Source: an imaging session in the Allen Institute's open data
# In motor cortex, a few shared cells answer their neighbours' bursts

When one excitatory neuron in this patch of mouse motor cortex was made to burst, often with a close neighbour or two, almost none of the cells around it were measurably excited. A handful responded strongly, and it was largely the same handful whichever nearby neuron had burst. Sixteen of 370 active cells received 93% of all the excitatory links detected at a distance. As they responded, a wider set of cells dimmed. A similar pattern appeared without stimulation while the mouse worked for water.

The session was meant to study something else: how a mouse learns to control a water spout with a single neuron. That day the neuron showed no clear learning, and performance fell. What the recording offers instead is an unusually clear view of what is probably the local feedback-inhibition loop. All measurements come from one field in one mouse, and the cell types proposed for them are inferences.

## The circuit and the experiment

Excitatory pyramidal cells in layer 2/3 contact each other sparsely and weakly, and contact inhibitory interneurons much more often. Other work has described two routes by which that inhibition returns. Parvalbumin interneurons can fire in response to a single pyramidal spike, which barely affects somatostatin interneurons (Jouhanneau and colleagues, 2018, PMC5906477). Somatostatin-expressing Martinotti cells respond to bursts, because their input synapses strengthen with each successive spike. They then inhibit the surrounding pyramidal cells after a delay (Berger and colleagues, 2010, in rat layer 5 slices, PMC2935452).

The mouse was a ten-month-old female in her eighteenth session of the task. Glutamatergic neurons of the Slc17a6 (VGLUT2) lineage carried the light-gated channel ChRmine and a calcium indicator. A virus supplied a second indicator, GCaMP8s, to neurons generally. Inhibitory cells should therefore be visible but not directly excitable by light.

One plane, 170 µm deep in primary motor cortex, was imaged 58 times a second. Activity is given as ΔF/F, the fractional change in a cell's fluorescence. Distances assume a field about 830 µm wide, which gives cell bodies a normal size. The recorded calibration would double every distance.

A laser was aimed at 50 chosen neurons one at a time, for 82 ms every 1.15 s. There were 619 usable stimulations before the task and 1,888 after it. At 46 sites the targeted cell responded, with a median of 1.3 ΔF/F. This was a strong burst, above more than 99% of a typical target's activity during the task. At most sites some immediate neighbours also brightened, so only cells more than 40 µm from a site count below.

Between the two mapping blocks came a short rest and 64 complete trials. After a tone, the brightness of one "conditioned" neuron stepped a spout toward the mouth. The mouse had ten seconds to bring it within reach.

## Sixteen cells collect nearly all the excitation

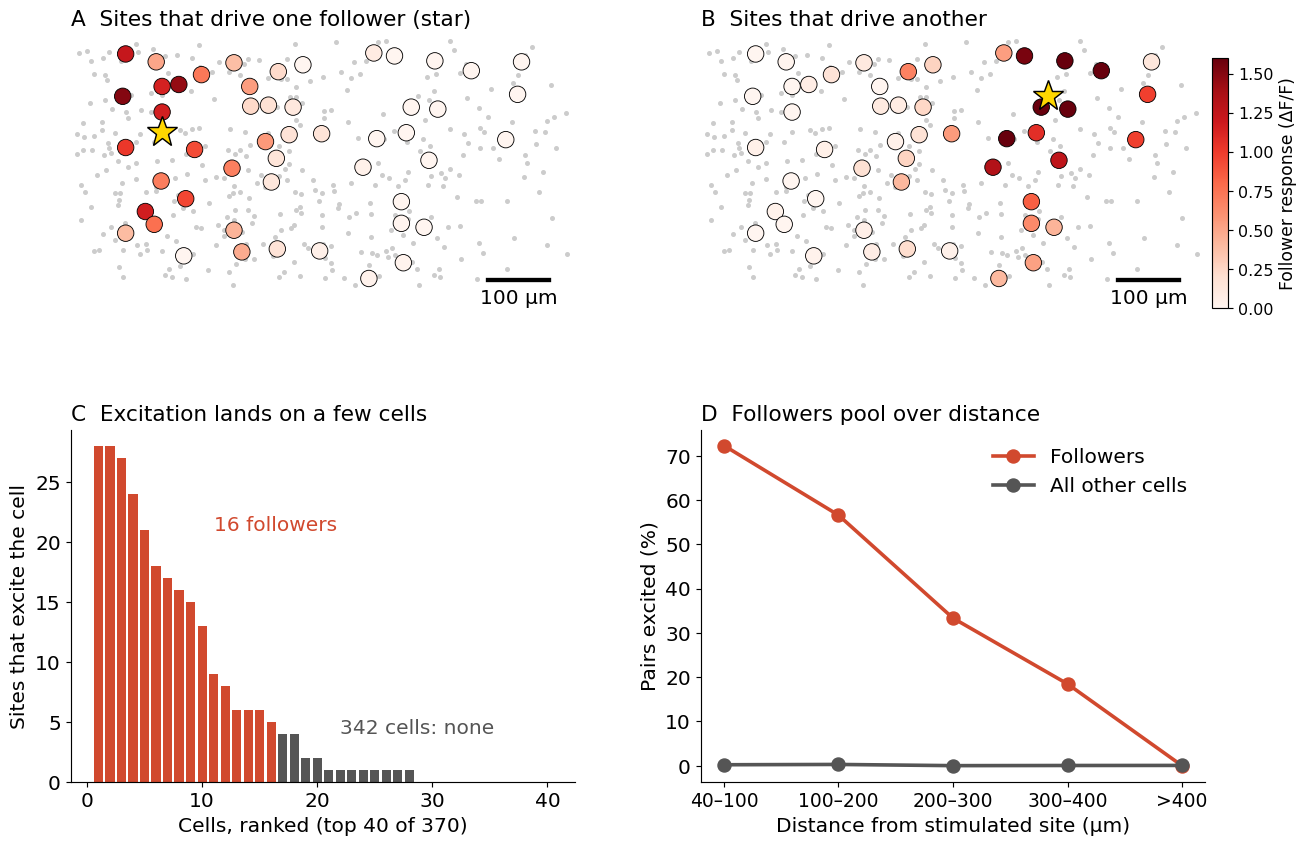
Among 18,194 pairings of a site with an active cell, 267 showed clear excitation, where chance would give about eight. Of these, 247 belonged to just 16 cells, each excited from at least five sites. I call these cells followers. They made up 4% of the active population, while 342 cells were excited from no site at all.

Each follower listened to a territory around itself (panels A and B). Sites 40 to 200 µm away excited a follower in 61% of pairings, against 0.3% for other cells. The five strongest followers answered 69 of 72 such pairings. Responses weakened by about two thirds every 120 µm and had all but vanished beyond 400 µm. Because the territories overlapped, a typical site recruited five followers, and 49 of the 50 sites recruited at least one.

The stimulated excitatory cells barely excited each other: one of 713 pairings at 40 to 200 µm. Weak connections that produce no spikes would be invisible here, so this describes who fires and not who is connected.

Follower responses were large, with a median of 0.24 ΔF/F and a maximum of 1.8. Each of the five strongest followers answered its best site on nearly every trial, though the weakest followers answered on only a minority. The pattern was not a product of selection. Twelve followers could be identified from the first block alone, and every one answered six or more sites in the second. Nor was it background glow, since the tissue immediately around the followers did not brighten after the light.

Followers also seemed indifferent to what their inputs did during behaviour. Once distance and overall responsiveness were allowed for, the similarity between a target's task activity and a follower's did not predict the strength of their link (correlation 0.04). The likely mechanism is dense convergence, in which a follower samples most nearby excitatory cells regardless of their role.

## Followers rise after the stimulated cells

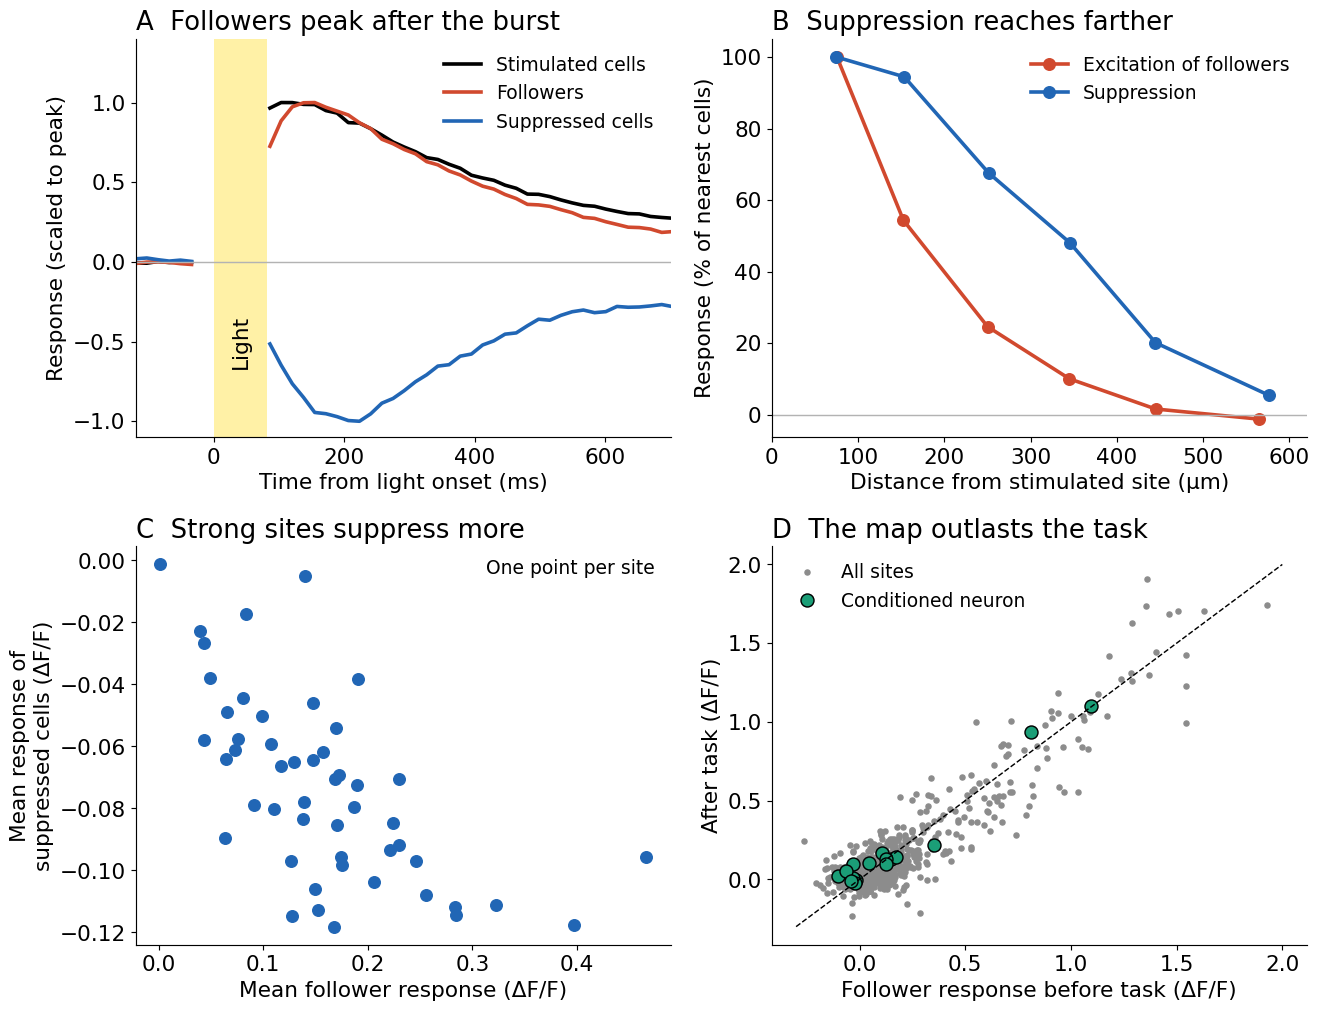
When the light went off, the targets had already reached 96% of their peak, whereas followers were at 71% and still climbing (panel A). They peaked about 150 ms after light onset, roughly 30 to 50 ms after the targets. A synapse that strengthens during a burst would give such a lag, although cell types also handle calcium differently.

There was only a hint that one burst strengthened the next. On 33 occasions the same site was stimulated twice running, and the second follower response was about 20% larger than usual, with no higher peak in the target. Earlier drive from a different site gave no boost. Transmitter release may stay raised at the synapses just used, but the increase appeared at only seven of eleven sites and could be chance (p about 0.1).

Dense pooling and delayed recruitment suggest somatostatin interneurons. No marker confirms this or excludes parvalbumin cells. Another possibility is that followers carry ChRmine and the beam struck their dendrites. That fits poorly with their delay and with their answering so many nearby sites. The two followers that lay within 15 µm of the beam also gained little from being so close: they gave 1.0 and 0.15 ΔF/F, against 0.8 and 0.4 from their best distant sites.

Two observations do argue against a strictly one-cell source. Four sites drove followers even though the nearest outlined cell did not respond. And the size of a target's calcium signal predicted little of the follower response, either across sites (correlation 0.13) or across trials (0.05). Some sites probably fired more than one neuron, including cells outside the imaged plane.

## Suppression spreads farther than excitation

Suppression was more common than excitation, appearing in 462 pairings. With all sites pooled, 128 cells, or 35%, were measurably dimmed by stimulation. The effect was concentrated in 29 cells, each suppressed from at least five sites. Near a site they dropped by about 0.10 ΔF/F, reached their lowest point near 200 ms and had half recovered by about 450 ms. Half of the drop was already present when the light went off. Its onset was hidden by the light, so whether followers fired first is unknown.

Suppression reached about twice as far as excitation, weakening by two thirds over about 300 µm (panel B). That is expected if it crosses two synapses, first to an interneuron and then outward along its axon. Its dependence on distance also argues against a general startle to the stimulus.

Sites that drove followers harder produced deeper suppression (panel C; correlation −0.62, or −0.55 allowing for site position). Among repeats of one site, larger follower responses also went with slightly deeper suppression (about −0.2). That is weaker evidence, since unrecruited followers showed half the effect, and followers and suppressed cells also moved in opposition between flashes. Followers are thus a plausible source, but they were never silenced, and unseen parvalbumin cells could contribute.

The 29 suppressed cells were distinctive. They were twice as bright as ordinary cells, and they fluctuated continuously instead of producing isolated transients. My guess is that many are steadily firing interneurons, such as VIP cells, which somatostatin cells are known to inhibit (Millman and colleagues, 2020, PMC7591255). But calcium reveals inhibition only in a cell that is already firing. Indeed, these cells were suppressed nearly twice as deeply when their ongoing activity was high as when it was low. Quiet pyramidal cells may receive just as much inhibition unseen.

## During behaviour the followers act as one group

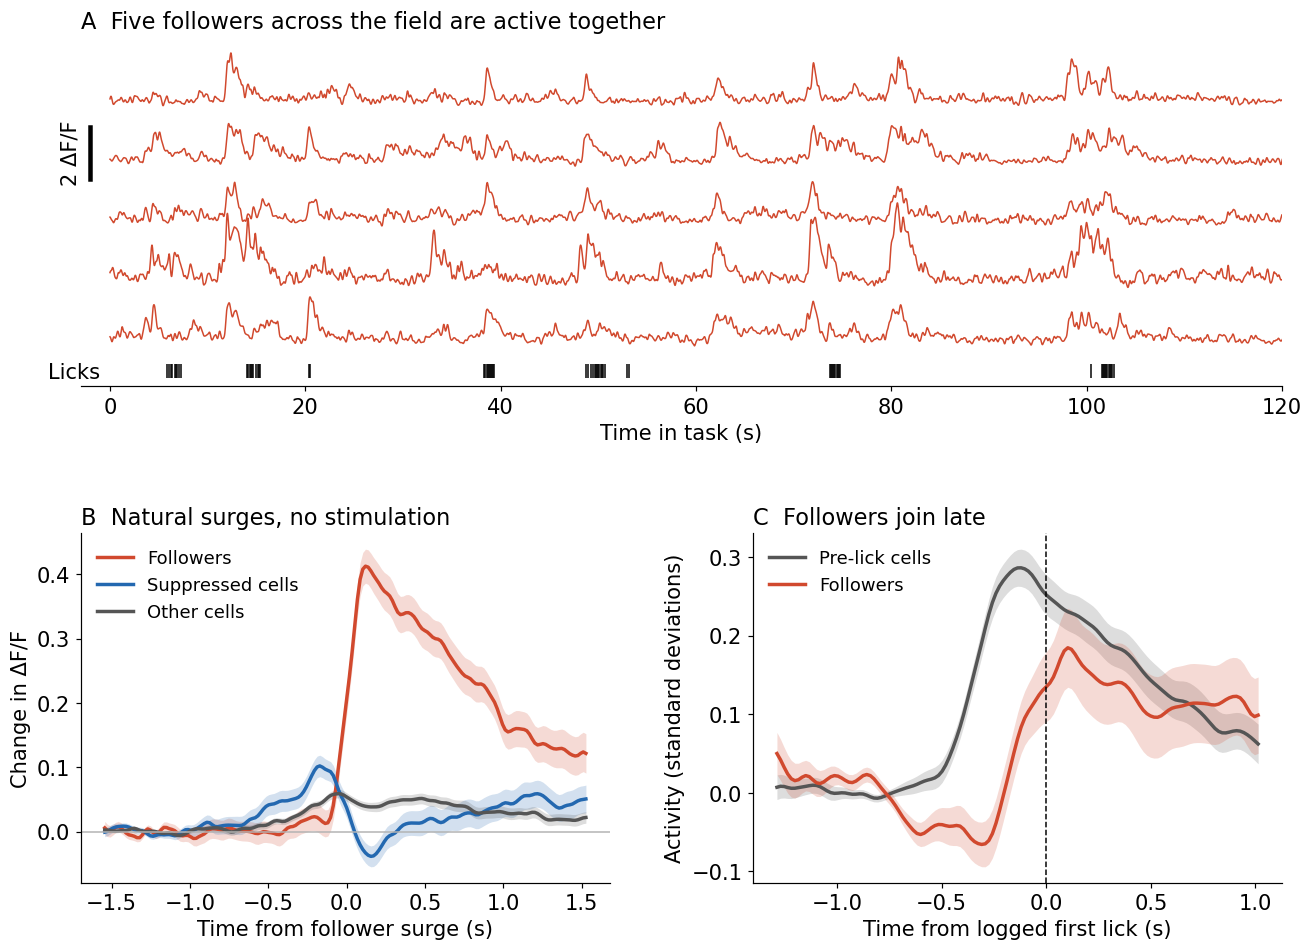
Although identified purely by stimulation, followers were also active together during the task (panel A). The median correlation between two followers was 0.36, against 0.02 for ordinary cells and 0.05 for cells with equally clear signals. Fourteen of the 16 were more active in the task than at rest.

Surprisingly, their territories left little mark on this coordination. Followers more than 400 µm apart were about as correlated (0.35) as those within 200 µm (0.36). Natural drive to these cells is probably shared widely, whether through broad surges of local activity or through input from elsewhere.

Licking and average background fluorescence explained little of the coordination, leaving 0.34, and it was present at rest (0.29). Discounting the main patterns shared by dim structures across the field halved it to 0.17. Some of it may thus reflect tissue movement or widespread input.

Something like the evoked pattern also occurred naturally (panel B). In 83 sharp surges of follower activity, the rest of the population rose first, the suppressed cells by about 0.1 ΔF/F. Then, as followers climbed, 26 of those 29 cells fell back, on average to around their baseline or just below. Across all cells other than followers, those most dimmed by stimulation tended to fall most in these surges (correlation 0.50). Tissue movement alone would not readily pick out the same cells. The loop revealed by artificial bursts may therefore cut short natural rises in activity.

Pupil, eye movements and running were not available, so arousal could not be measured. One indirect sign of state was a set of 26 cells much more active at rest than in the task, whose activity waxed and waned during mapping. Evoked follower responses stayed within about 5% of their average whether that activity was low, middling or high.

## Around a lick, followers join late

Only 21 cells (6%) brightened at trial onset. In the half second before a rewarded bout of licking, 76 cells (about 20%) were brighter than in the preceding second and 37 were dimmer. Chance would give about two of each.

The rise did not require imminent water. Before 31 bouts that began well apart from any reward, mostly with the spout still, 92% of the same cells rose again, about half as strongly. They may help prepare mouth movements, but the tissue probably shifts at this moment too. Of 47 bright, nearly silent structures, 20 also changed, some up and some down. Discounting the patterns shared by dim structures left only about 20 rising cells, although that also removes real activity with the same timing.

The rising cells were halfway to their peak 0.36 s before the logged first contact of the tongue (panel C). The behavioural and imaging clocks may differ by about a quarter of a second, so the true lead could be nearer 0.1 s. The order among cells does not depend on that. Followers first dipped, then reached their halfway point about 0.21 s after the other cells. They may need sustained input, or be inhibited at first: about half of the suppressed cells were among the early risers.

Preferences were largely stable. Of 153 cells activated before licking or after reward, 95% kept their preference for one of those periods from the first half of the rewards to the second.

## The conditioned neuron held steady while performance fell

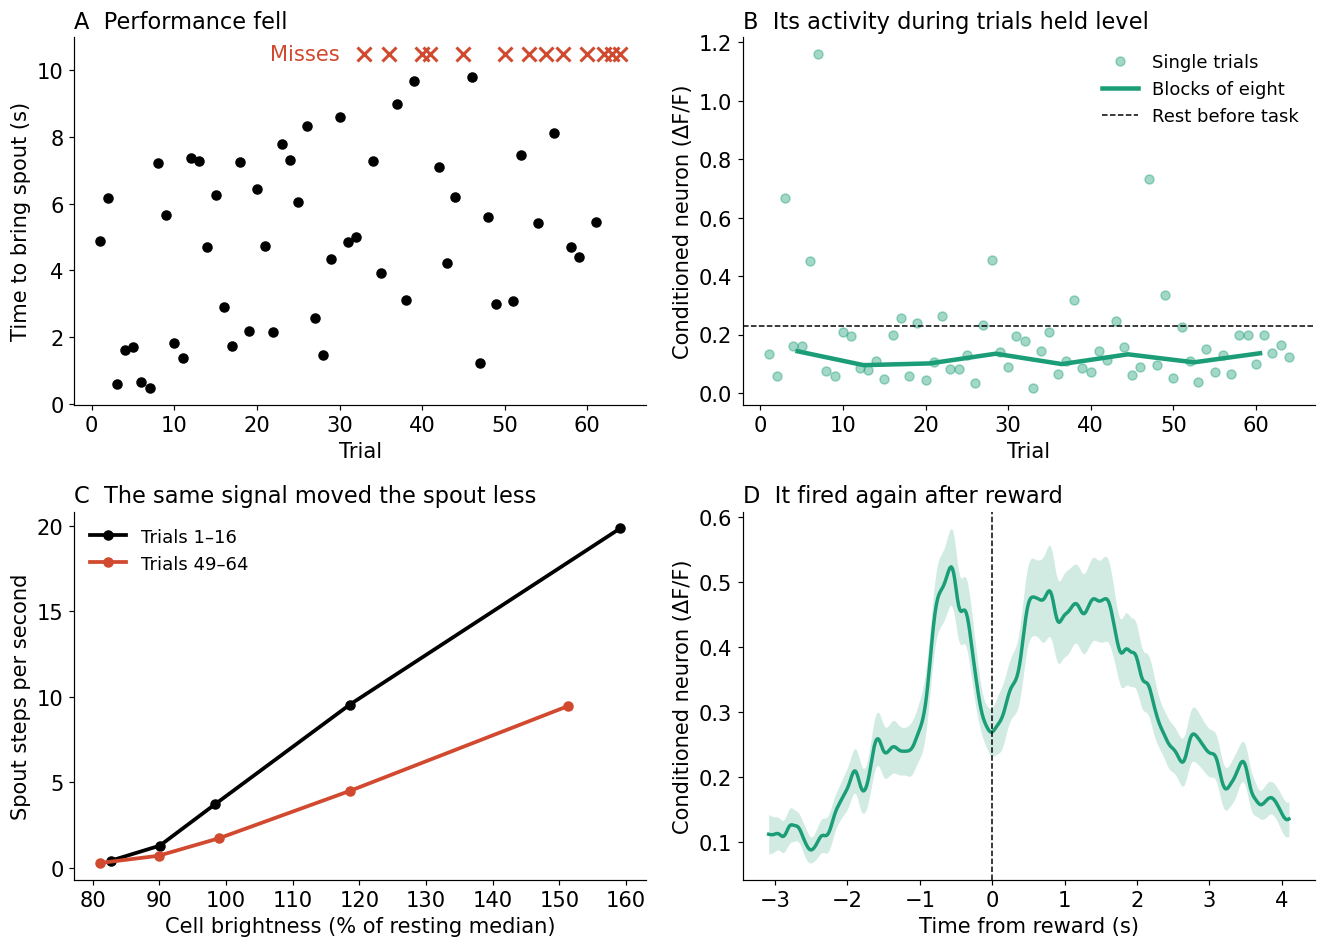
The conditioned neuron did control the spout. Its activity tracked the spout's steps with a correlation of 0.75, and no separate cell exceeded 0.4. Mice in this task typically raise that neuron's activity and improve within tens of trials (Daie and colleagues, 2026 preprint, PMC12991118). This mouse succeeded on all of her first 32 trials and on only 19 of the next 32 (panel A).

The neuron had not tired. Allowing for a 6% dimming of the whole field, its activity during trials averaged 0.12 ΔF/F in both halves (panel B). Nor had the mouse obviously lost interest, since she collected late rewards as promptly as early ones, with about ten licks in the first two seconds.

What changed was the conversion of brightness into movement (panel C). A moderately raised signal produced 9.5 steps per second in the first 16 trials and 4.5 in the last 16. The controller's settings may have changed, or its view of the cell may have drifted. Either way, the decline mostly reflects a harder task to which the neuron did not adapt.

There was little reason to adapt at first. Under the session's average conversion, the neuron's resting activity alone would have delivered the spout in 96% of ten-second periods, a generous estimate given the real misses. Its activity across the whole task, about 0.20 ΔF/F, was close to that resting level of 0.23. It was lower within trials partly because a new trial waits for the neuron to fall quiet.

Its natural timing was also unhelpful (panel D). The peak before reward is built into the task, but the second peak is not. Large transients came at 12 per minute in the two seconds after reward, against 4 per minute while they could move the spout. The pause before the next trial lasted 6.3 s after the stronger of these responses, against 3.3 s after the weaker.

One result points toward learning. Activity in the last second before reward grew faster in this neuron than in 98% of cells. But the trend was borderline, and a less responsive spout would itself select larger bursts as the ones that finish a trial.

## The map of influence outlasted the task

Follower responses to individual sites were nearly the same before and after conditioning, with a correlation of 0.92 (second figure, panel D). Measurement noise alone would have allowed 0.95, and slow drift of the preparation could explain the shortfall as well as plasticity. Even with distance and overall strength allowed for, the two maps correlated at 0.74.

The conditioned neuron was itself one of the stimulated cells. It gave the same burst before and after the task, 2.1 ΔF/F, and recruited six followers. Its mean effect on followers went from 0.14 to 0.17 ΔF/F, within trial-to-trial variation. Daie and colleagues found that connections changed from one day to the next as mice learned. A stable map within a session without clear learning is compatible with that, although small changes among excitatory cells would have been missed.

The session shows that a local burst in this layer is funnelled into a few shared cells and accompanied by suppression over several hundred micrometres. That these cells are somatostatin interneurons is a suspicion drawn from other work. A further guess is that any neuron trained to burst must do so against this loop, recruiting the very cells that quieten its neighbourhood. That could help keep learned increases in activity confined to a few neurons.

